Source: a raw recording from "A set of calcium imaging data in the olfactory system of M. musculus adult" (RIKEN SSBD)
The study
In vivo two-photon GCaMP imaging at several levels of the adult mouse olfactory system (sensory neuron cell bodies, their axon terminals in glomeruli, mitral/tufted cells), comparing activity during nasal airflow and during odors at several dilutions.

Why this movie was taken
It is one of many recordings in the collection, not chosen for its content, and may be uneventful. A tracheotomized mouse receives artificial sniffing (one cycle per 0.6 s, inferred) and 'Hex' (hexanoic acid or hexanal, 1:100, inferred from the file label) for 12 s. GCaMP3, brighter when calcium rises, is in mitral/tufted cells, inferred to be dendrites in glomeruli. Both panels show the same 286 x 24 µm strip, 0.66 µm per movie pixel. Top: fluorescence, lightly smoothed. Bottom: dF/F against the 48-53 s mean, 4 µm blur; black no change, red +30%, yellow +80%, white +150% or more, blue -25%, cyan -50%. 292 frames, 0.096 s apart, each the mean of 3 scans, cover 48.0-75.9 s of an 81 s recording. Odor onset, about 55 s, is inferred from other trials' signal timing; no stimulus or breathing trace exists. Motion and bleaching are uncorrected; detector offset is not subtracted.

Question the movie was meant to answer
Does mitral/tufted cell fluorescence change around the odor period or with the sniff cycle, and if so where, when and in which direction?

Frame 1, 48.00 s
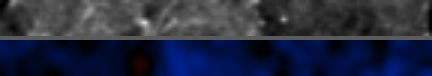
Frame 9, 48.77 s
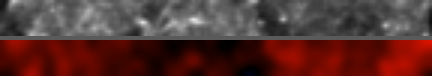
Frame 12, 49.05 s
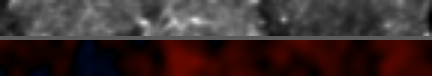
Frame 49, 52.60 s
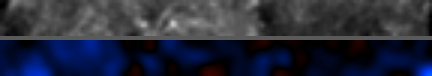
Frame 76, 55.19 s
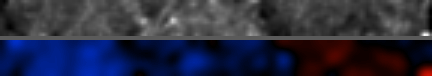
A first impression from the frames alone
Airflow pulses are staggered between territories before odor, and odor pulls them together. Seen and measured in the notes: before odor the first neuropil leads by about 0.05-0.1 s, during odor the lead shrinks to about 0.03 s or less, and it partly returns afterward. The notes say all four trials agree. Known: mitral and tufted cells can lock to different sniff phases. Inference: airflow input and inhibition may set separate phases, while strong odor input imposes a common one. Larger signals with different rise times, or averaging over 0.096 s, could bias apparent lag.

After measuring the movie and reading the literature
Odor realigns sniff-locked pulses of two neighbouring territories
In four recordings of one small strip of mouse olfactory bulb, one patch brightened about 70 thousandths of a second before its neighbour on each puff of clean air, the two became nearly simultaneous during odor because the early patch was delayed, and the gap came back afterwards; a third patch did not follow as clearly.

Every artificial sniff, even without odor, brightens the mitral/tufted dendrites in this strip once per 0.6 s. Do neighbouring territories do so at different moments, and does odor pull them together?

What cannot be tested comes first. There is no sniff trace, no unaveraged scan, no sensory-axon movie and no odor-free trial, so cause and mechanism are inference. All four movies are one field and one odor.

The firm result concerns two territories. In clean air the left one (A) leads the middle one (B) by 61-80 ms; in odor the lag is -7 to -25 ms; afterwards it is +60 to +91 ms. This holds in 4 of 4 trials and in both halves of the strip. B's peak trails A's by over 20 ms in 32 of 40 cycles before, 19 of 72 during and 36 of 44 after odor. The lag steps at territory borders.

The wider claim, that all territories are pulled together, is weaker. The phase spread of the three falls in 4 of 4, but to half or less early in odor in only 2 of 4. By peak times the right territory (C) still trails A by over 20 ms in 58 of 72 odor cycles, against 29 of 40 before. B and C separate in 4 of 4. The A-B lag also drifts down before odor in 4 of 4, so part of the change may not be odor.

Against a trial clock A is delayed 76-106 ms, B by at most 29 ms and C by 24-85 ms. Late in odor A oscillates with near pre-odor amplitude while delayed 82-98 ms.

Could processing produce it? Averaging three scans treats all territories alike; simulated equal-phase signals of unequal size gave a mean lag of 0, SD 9 and maximum 30 ms for single trials with noise I chose. An injected 50 ms was recovered. Simulated indicator nonlinearity reached 11 ms and maximal light leak 14-23 ms. The one-cycle filter cannot explain it, since windows clear of the odor step agree. The strip is one thin optical section, and 48-75.9 s is an excerpt; neither creates a relative lag, but both limit generality.

The best reading is a territory-specific odor phase shift on an airflow-set rhythm. That is the subject of the probable source, Iwata et al. 2017, which I could not open. The nearest paper I opened finds mitral cells advancing toward tufted cells in odor; what differs here is the delay of the early territory. I rate it a new case of a known kind.

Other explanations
1. Odor replaces the airflow rhythm with an odor rhythm of nearly common timing: about 15%, not excluded; closest to the first reader. Against: B-C separation in 4 of 4.
2. Slow drift of phase within the trial, unrelated to odor: about 5% as the whole cause. For: A-B falls from pre1 to pre2 in 4 of 4. Against: it becomes negative in odor and returns to +60 to +91 ms afterwards in 4 of 4.
3. Indicator nonlinearity or unequal amplitudes: about 5%. Equal-phase simulations gave -2 to +11 ms, -1 to +5 at A-like gains, versus 76-106 ms; parameters are mine, not measured.
4. Light leak from C: about 3%. A's brightening allows at most 0.18-0.23 leak, predicting 14-23 ms. Border subtraction keeps the A-B change (pre +94, odor -24/-16, post +90), but makes C's post-odor phase unstable.
5. Motion: about 2%. Sniff-rate shift is mostly 0.01-0.15 px, but up to 0.25 px in main before odor and 0.19 px in odor. Main gives the same A-B change as steadier trials.
Sensory origin versus bulbar inhibition cannot be separated within the best reading.

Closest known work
Nearest opened: PMC7378796. In anesthetized mice putative mitral cells move earlier in odor (268.6 to 206.7 ms after inhalation) while tufted cells stay (150 vs 160 ms), narrowing a baseline gap. Same: one class moves, one stays, gap narrows. Differs: spikes of single cells, and the late class advances; here an early territory is delayed. What is left as new against it: the delay of an early territory, in one field.
Iwata et al. 2017: NOT opened, no PMC id found; probably the same data and effect.
PMC12506969 (passages opened): restates glomerulus-specific airflow oscillation and phase coding; own work on airflow discrimination.
PMC6597857 (passages opened): artificial inhalation imaging; diverse odor latencies; clean-air responses too rare to compare.
PMC3260228 (passages opened): most mitral/tufted neurons keep their rate over a breath while their timing carries odor information; spikes.
PMC8059884 (passages opened): glomerulus- and odorant-specific input latencies.

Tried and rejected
My first draft said the spread 'about halves' and the order reverses. Peak timing and trial counts do not support that fully: at most half in 2 of 4 early and 4 of 4 late, and A and B simply coincide by peaks. Withdrawn. Its pre window also ran to 55.0 s, where the baseline filter touches the odor step; redone to 54.3 s with the same A-B result. The first simulation wrapped phase and was discarded; redone in a check. Full border subtraction makes C's post-odor phase meaningless. One common odor-added phase not supported.

